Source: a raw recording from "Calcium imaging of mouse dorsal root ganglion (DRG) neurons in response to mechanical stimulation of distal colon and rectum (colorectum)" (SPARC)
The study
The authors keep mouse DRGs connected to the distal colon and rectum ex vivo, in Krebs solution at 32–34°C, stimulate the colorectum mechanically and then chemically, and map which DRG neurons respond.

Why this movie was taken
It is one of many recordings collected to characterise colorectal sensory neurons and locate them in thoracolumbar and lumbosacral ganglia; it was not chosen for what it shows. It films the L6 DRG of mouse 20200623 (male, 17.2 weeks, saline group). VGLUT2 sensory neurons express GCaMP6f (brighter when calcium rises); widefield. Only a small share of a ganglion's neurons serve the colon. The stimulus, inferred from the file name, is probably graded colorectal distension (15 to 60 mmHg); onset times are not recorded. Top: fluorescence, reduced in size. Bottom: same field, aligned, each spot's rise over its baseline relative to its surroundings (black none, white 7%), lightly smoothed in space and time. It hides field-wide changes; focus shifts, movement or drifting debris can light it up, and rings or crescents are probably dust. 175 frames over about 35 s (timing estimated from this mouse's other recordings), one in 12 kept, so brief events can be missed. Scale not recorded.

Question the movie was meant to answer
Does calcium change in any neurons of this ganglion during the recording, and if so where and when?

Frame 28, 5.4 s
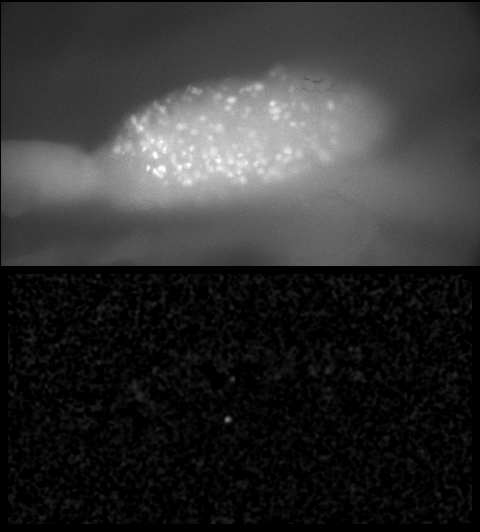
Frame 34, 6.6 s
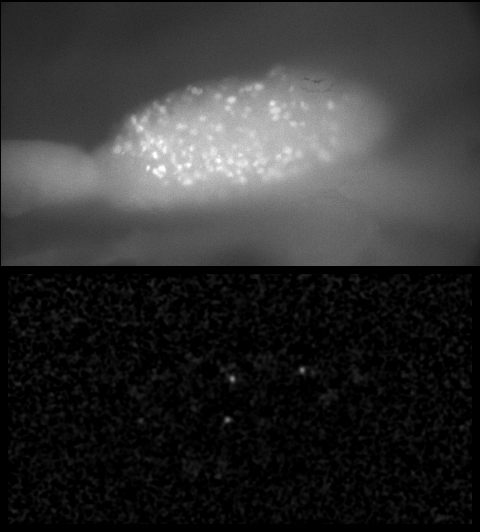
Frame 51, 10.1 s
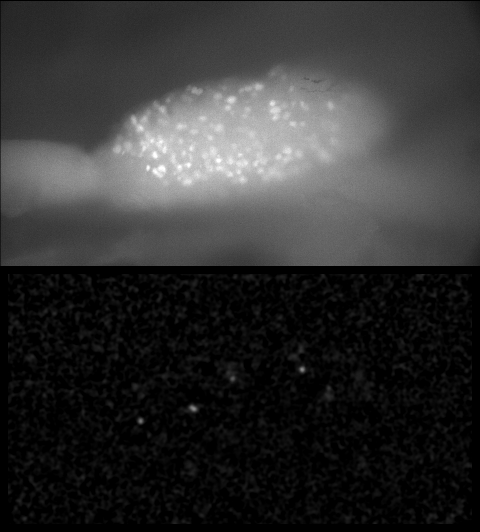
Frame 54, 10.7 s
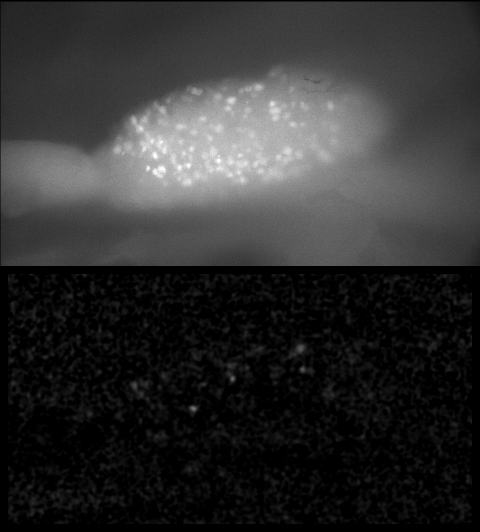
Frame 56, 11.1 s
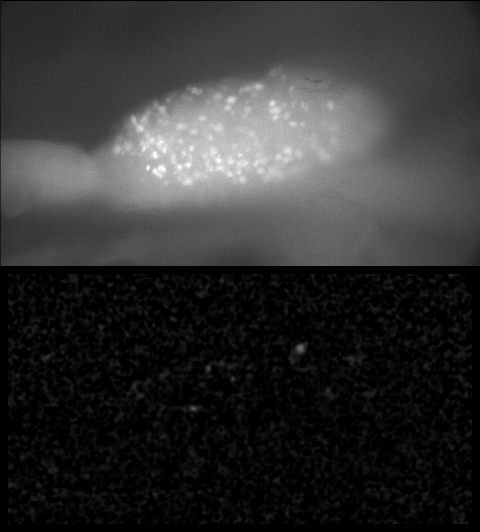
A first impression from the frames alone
Three widely separated neurons share four discharges about 6.4 s apart, then all stop. Seen: these three somata rise together near 5.5, 12, 18.3 and 24.8 s, sink together near 11.5, 18 and 24.4 s, and do not restart after about 31 s. Known: this preparation has used 5 s pressure steps of 15, 30, 45 and 60 mmHg [PMC6513768]. Inference: an outside timed drive, probably stepped distension, acts on all three, and the cells recover the missing stimulus times. A shared intrinsic rhythm is unlikely because a fifth onset near 31 s is absent.

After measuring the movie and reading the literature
Gut-stretch neurons follow four timed pressure steps
In one mouse ganglion, three of ten active nerve cells brighten together four times in step with tissue movement visible in the same movie, most likely because they are following the four planned gut stretches, which is the ordinary response this experiment was built to find.

No pressure record exists for this movie, so the cause of the steps is inferred. What is seen is that three of ten active cells share four timed responses.

Sensory neurons of the distal gut report stretch, and this preparation stretches the gut in timed steps while filming the ganglion. In raw fluorescence, each soma divided by its surroundings, three distant cells rise by about 5-12% in four episodes. Their correlation with a four-step template is 0.78-0.85, above every shifted template (best 0.42) and all 175 control somata (best 0.51). Display, smoothing and our registration did not create this: uncorrected frames give the same values. One frame in 12 was kept, which could hide brief events but not make seconds-long ones. The cells do not return to baseline between episodes, and the tapered-end cell starts at half size.

The timing can be recovered without any neuron. Blank borders left by alignment record tissue movement at about 5.0, 11.4, 18.1 and 24.4 s, each relaxing about 5 s later, with no fifth step. Fluorescence rises 0.2-0.6 s later. Similar four-step movement occurs in three of four distension movies, two from other mice, and not in the one shear movie.

Neural repetition is weaker. In the second L6 distension movie the mid-ganglion cell follows all four steps, the tapered-end cell follows the last three, and the cell by the strands is silent, perhaps out of focus. The L1 movie shows no locked spot in eight, and in both S1 movies movement cannot be separated from calcium. In shear none of the three shows the four-step pattern; the mid-ganglion cell responds in its own way. The test is imperfect: another cell passed it in the shear movie, so I do not count that cell.

Movement is the serious rival because it shares the clock, and one release response shows no lag. Against it, control somata change by at most 0.72% cyclically and misalignment is at most 0.34 pixel.

The source paper describes 5 s steps of 15-60 mmHg and defines afferents that answer all four. An earlier paper by the same group reports such cells scattered across L6. Only the recovered step times are new, and they are useful for annotating this file, not new biology. Threshold class is open, since the tapered-end cell missed the first step in the second movie.

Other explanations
Motion or focus artefact locked to the steps: about 4%. For: same clock; one half-fall has no lag; Lyr1_2 controls reach r 0.48 and S1 movies show pure motion signals of several percent. Against: in the main movie 175 control somata change at most 0.72% against 4.8-8.3%; residual shift at most 0.34 px; result identical without our registration; midB responds with another time course in shear.
Field-wide light change: under 1%. One ~3% dimming at 10-11 s only, removed by the ratio; other troughs have none.
Shared intrinsic rhythm or coupling: about 1%. Against: external movement clock, no fifth event.
Outside drive other than distension (gut contraction, valve knock): about 4%. Against: ~5 s steps and short gaps recur in two other mice.

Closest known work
Nearest: PMC7991386 (opened): same group, preparation, stimulus and cell classes; 456 colorectal neurons. Differs only in that these individual cells are not identified in the parts read.
PMC6513768 (opened): same 5 s steps of 15-60 mmHg, 791 neurons; LT-muscular and muscular-mucosal cells scattered widely over L6, which covers 'widely separated'. Differs in microscope (10x, 100 frames/s, 27 s).
Left as new: only the recovered step times for this unlogged file.

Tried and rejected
Correlating directly with raw border width ranked image-edge spots (10,163) and (10,171) highly; border artefacts. First clock failed on the S1 movies because displacement exceeded the strip; a wider strip recovered it. S1 search for locked neurons: positive and negative peaks of similar size (0.076 vs 0.089; 0.037 vs 0.029), so not separable from motion. Counting midA as a follower: rejected after it also 'locked' in the shear movie. Lyr1_2 as the simultaneous second focal plane: displacement, step times and dimming differ, so probably a separate run. Two other Lyr1_2 spots, (364,130) and (361,114), correlate with its clock (0.61, 0.58) but are uneven across steps (6.5, 3.9, 2.2, 4.4%; 2.9, 0.0, 0.6, 0.6%) and not claimed.

